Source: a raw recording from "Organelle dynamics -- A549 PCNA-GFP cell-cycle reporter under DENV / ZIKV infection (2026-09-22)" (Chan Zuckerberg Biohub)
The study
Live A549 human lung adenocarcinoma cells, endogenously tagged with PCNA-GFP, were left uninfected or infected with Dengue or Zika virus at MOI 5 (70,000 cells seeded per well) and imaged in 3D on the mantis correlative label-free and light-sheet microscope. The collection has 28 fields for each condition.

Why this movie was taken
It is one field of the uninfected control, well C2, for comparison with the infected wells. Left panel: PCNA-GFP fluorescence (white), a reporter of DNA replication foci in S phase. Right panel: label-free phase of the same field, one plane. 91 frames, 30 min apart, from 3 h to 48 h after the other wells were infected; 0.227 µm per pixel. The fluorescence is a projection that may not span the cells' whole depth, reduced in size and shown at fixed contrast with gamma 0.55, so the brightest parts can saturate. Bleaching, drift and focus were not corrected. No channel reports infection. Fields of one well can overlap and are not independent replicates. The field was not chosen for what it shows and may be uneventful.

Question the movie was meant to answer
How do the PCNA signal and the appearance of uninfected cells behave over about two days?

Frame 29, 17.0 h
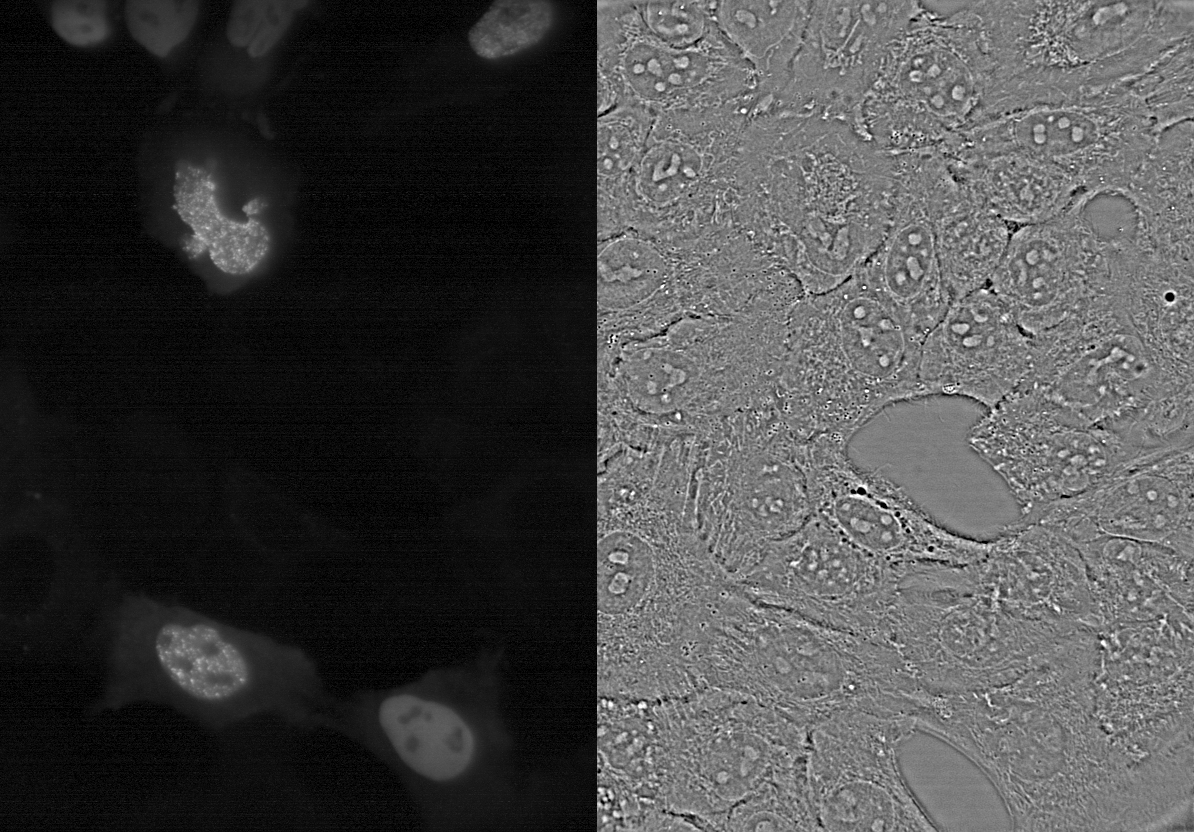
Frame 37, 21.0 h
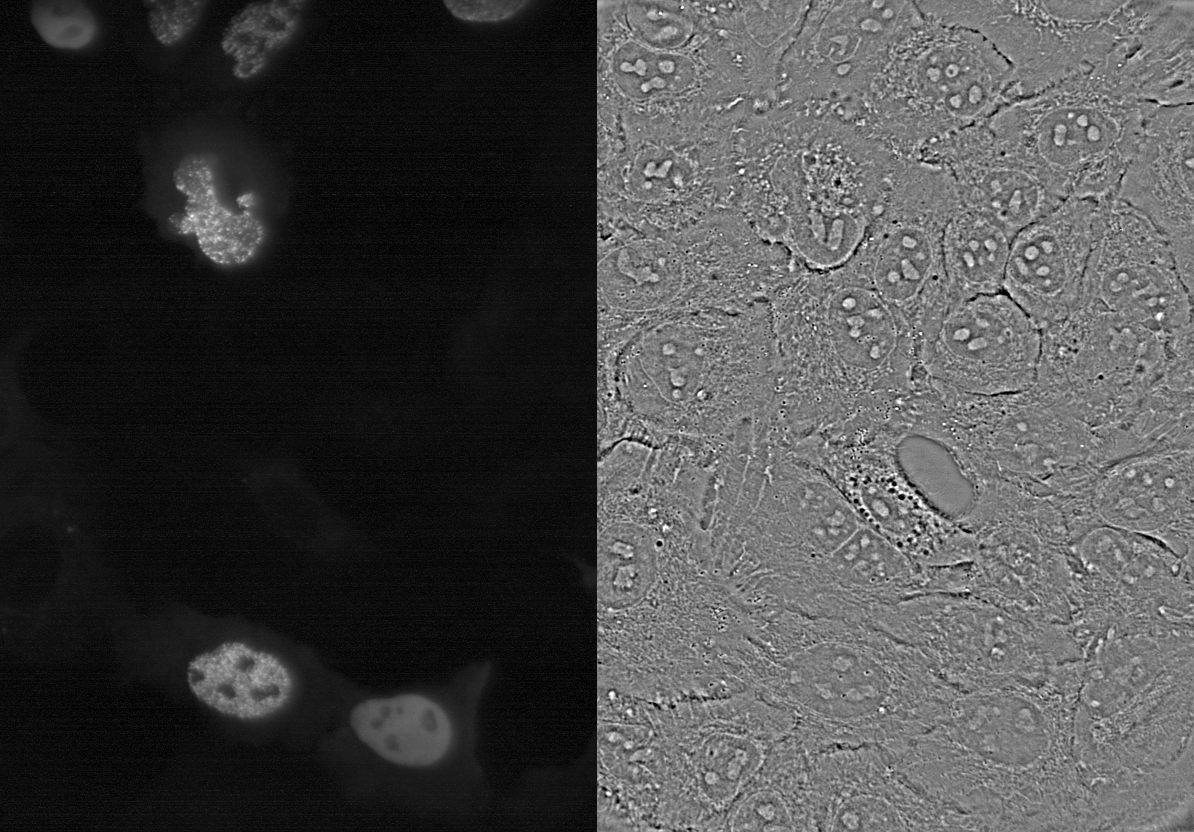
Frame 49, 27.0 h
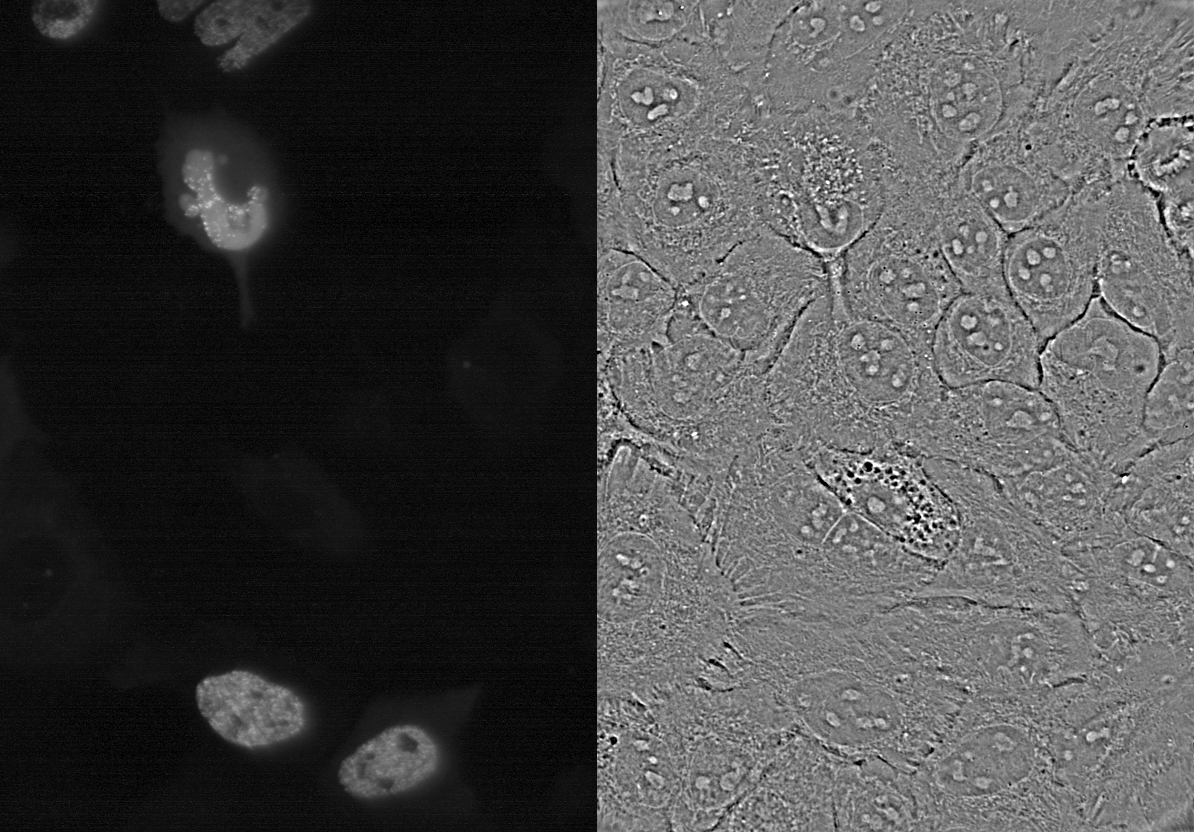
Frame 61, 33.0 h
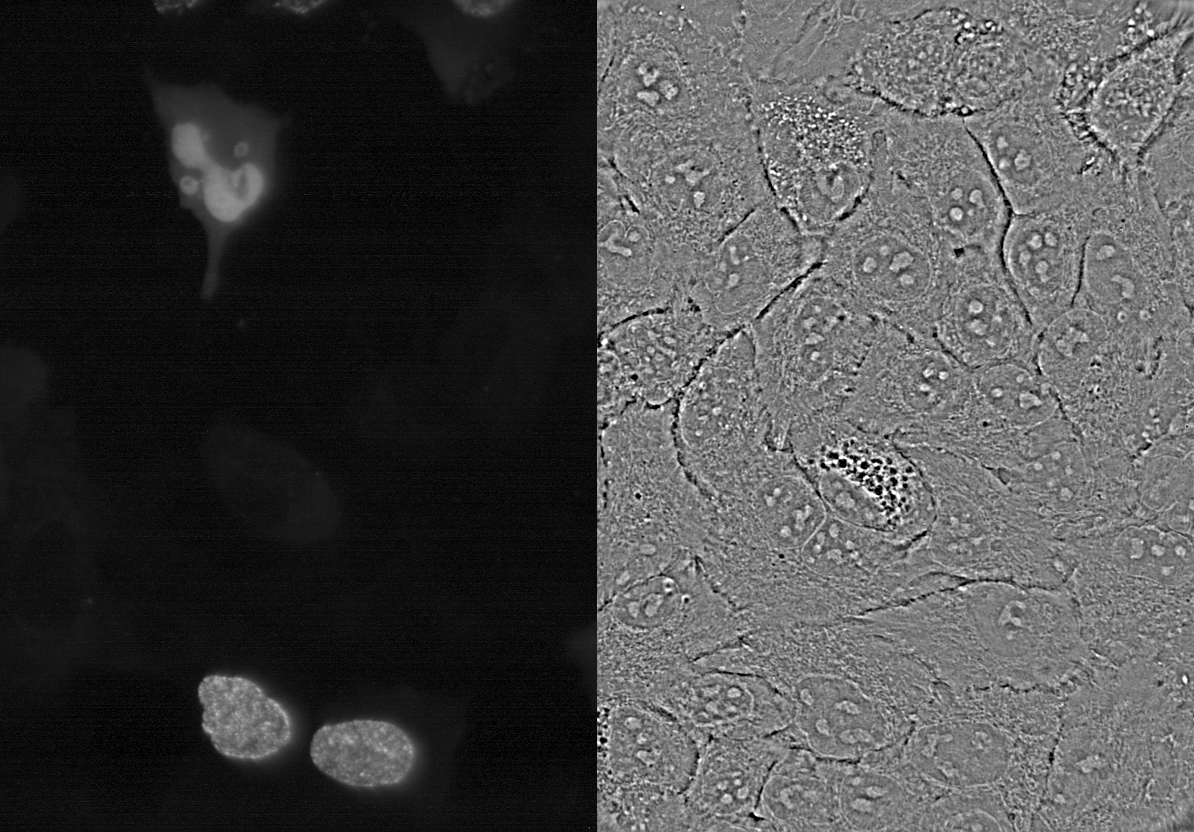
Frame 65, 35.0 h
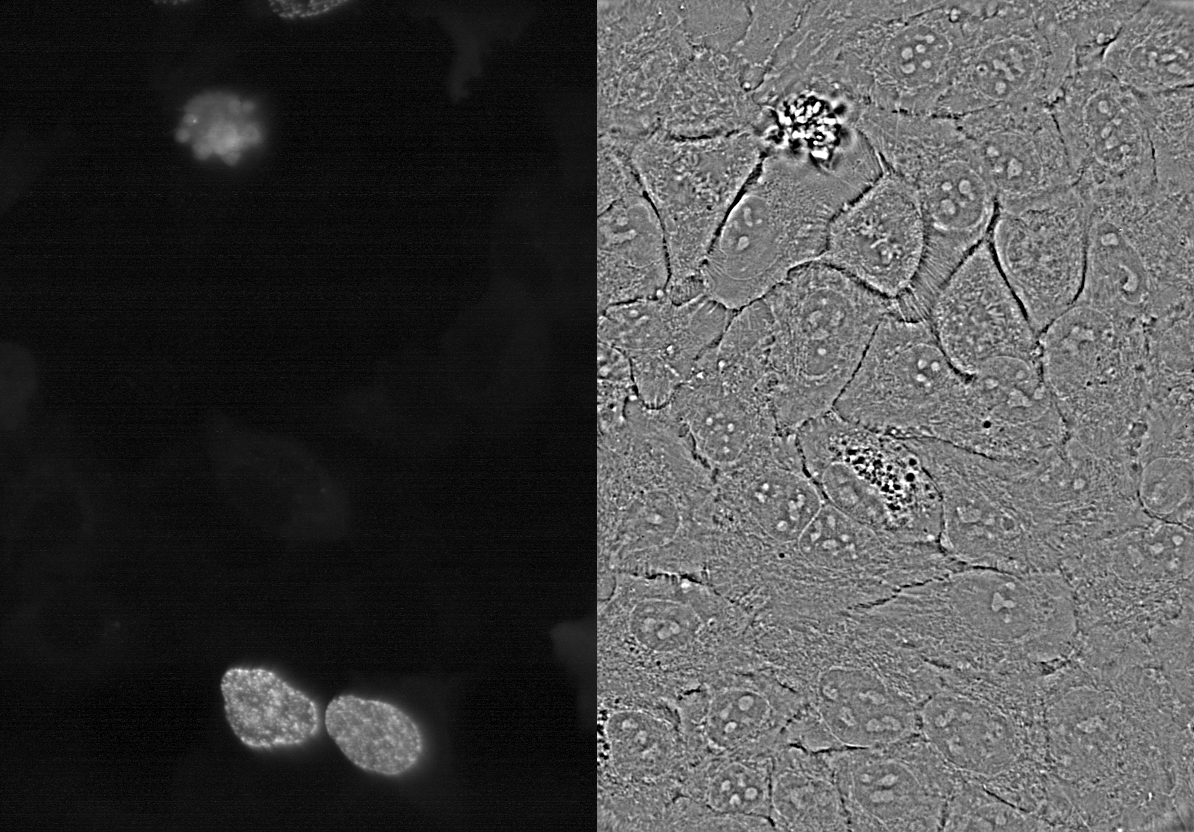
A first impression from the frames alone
Cytoplasmic PCNA-GFP drains at S entry and stays low through G2, so smooth G1 and smooth G2 nuclei look different. Seen: while their nuclei are smooth before S, both lower cells have clearly visible cytoplasmic PCNA-GFP, steady for many hours (3.0 to 15.5 h in one, to about 22 h in the other). After foci form the cytoplasm dims over a few hours and is almost black by 27 to 33 h. When foci disperse (39.0 h in one, 41.5 h in the other), the smooth nucleus is far brighter than the earlier smooth nucleus, yet the cytoplasm does not refill until mitosis. The upper cell replicating at 3.0 h also has almost no cytoplasmic signal. Unloading from forks therefore does not return PCNA to the cytoplasm. Inference: import or retention of PCNA, or its amount, changes at the G1/S switch and is reset only by mitosis. The earlier notes used foci alone; this ratio could separate G1 from G2 in a single frame, which matters for scoring infected cells.

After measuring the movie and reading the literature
Replication protein leaves the cytoplasm around S phase
In five of seven uninfected lung cancer cells followed into DNA copying, the replication protein PCNA became scarcer in the cytoplasm, but at least one cell that never copied its DNA lost it too, so an empty cytoplasm does not show that DNA has been copied.

PCNA is the clamp that holds DNA polymerase on DNA. What could not be tested comes first: the cause. Transport, synthesis and true cell volume cannot be measured in these projections, and all measured cells come from one control well.

Before S phase the two lower cells show PCNA in the cytoplasm; by late S and G2 it is nearly black. With gamma undone, the left cell's cytoplasm-to-nucleus ratio goes from 0.205 well before S to 0.140 just before, 0.020 at 9-15 h into S and 0.018 in G2; the right goes from about 0.11 to 0.04. Over seven cells caught entering S in five movies, the ratio at least halves in six, and absolute cytoplasmic signal is lower by late S in five. Only three of seven lose absolute signal in the first 3 h of S. In other2 one cell stays filled for about 7 h of S. So the description is right for most cells, but timing at S entry is loose.

In the left cell integrated cytoplasm falls about 90%, while whole-cell signal agrees within 13% before and at mitosis, against thinning or loss from the projection in that cell. The right cell's integral rises at S entry before falling, probably a mask error, and totals decline through G1 in both, so bleaching or background may contribute there. A projection that misses part of the depth is not excluded in the other cells.

The interpretation needs narrowing. In other4 a daughter never forms foci for about 33 h of measurement, with a flat nuclear total, yet its ratio falls from 0.135 to about 0.025 and its integrated cytoplasm from 214k to about 20k, recovering slightly at the end. Its sister also falls, though its nuclear total doubles. One clean counterexample suffices to break the rule that an empty cytoplasm means replicated DNA; it does not tell how common this is. Five cells reaching G2 show no large refill when foci dissolve, but four show a small rise, some of it glow. A large G2 cell's ratio rises without division as its nuclear PCNA fades.

The best reading is gradual nuclear accumulation after mitosis plus rising PCNA amount: between frames 25 and 72 the left nucleus gains about three times what its cytoplasm loses. An added switch at G1/S remains possible.

There is no source paper. The nearest opened, PMC5464964, reports low nuclear PCNA after mitosis, a rise to a two-fold plateau and cytoplasmic spread at envelope breakdown; PMC11311332 agrees. Only the interphase cytoplasmic time course is left as new.

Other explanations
1. A true import or retention switch at G1/S added to slow G1 loss (about 25%). For: absolute cytoplasm falls within 3 h of first foci in 3 of 7. Against: not in the other 4 of 7; D2 clears without S; other2's cell stays filled for about 7 h of S.
2. Trapping on forks alone (under 5%). Against: no large refill when foci dissolve (5 of 5, though 4 of 5 show a small rise) and D2 without forks.
3. Thinning or spreading. Against: integrated cytoplasm falls about 90% in main left and in D2. Tested in only 3 cells, and main right's integral is not clean. It may explain part of the G1 ring decline.
4. Projection: if it does not span the cell, cytoplasm moving out of the slab could look lost. Against: whole-cell signal agrees within about 13% before and at mitosis, in one cell only. Not excluded for the others.
5. Bleaching, focus, glow. Bleaching may contribute to the G1 fall in totals, but cannot lower C/N while nuclei brighten. Glow raises, not lowers, late C/N.
6. Slow nuclear loss in arrest: other5's large cell, smooth for over 30 h after S, drops 561 -> 178 and C/N rises to 0.07-0.095 without division, against 'reset only by mitosis' for the ratio.

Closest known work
Nearest, opened: PMC5464964, endogenous mRuby-PCNA. Same: nuclear PCNA stays low for 8-10 h after mitosis, rises around S entry for a further 10 h to a plateau about 2-fold higher, and redistributes to the cytoplasm at nuclear envelope breakdown; PCNA is lost in cell-cycle exit. Differs: in the passages read, nuclear PCNA is measured, with no interphase cytoplasmic PCNA or C/N. Left as new: only the cytoplasmic time course.

PMC11311332 (opened), HeLa. Same: mean PCNA rises gradually from the beginning of G1 until about 2 h after first foci, more slowly to the end of S, then plateaus in G2. Differs: no match for 'cytoplasm' in the text searched.

PMC5069676 (abstract only): active export gives cytosolic PCNA in leukaemia cells; not through the cycle.

PMC2882901 and PMC4448323 (abstracts only): chromatin-bound PCNA or nuclear patterns used for phase.

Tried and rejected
G1/G2 single-frame classifier from C/N: rejected, because the two never-replicating daughters in other4 sit at 0.023-0.09, overlapping G2 at 0.018-0.048. Thinning as the whole cause: rejected for main left and D2 by integration. Not usable: first script (image shape); the backward track of other3's lower cell before frame 37 jumped; other2's lower cell after about frame 46 leaves the field; late main right, other4's replicating cell and part of other5's large cell have neighbour glow. Not run: raw stacks, an infected-well measurement, alignment to birth in many cells.

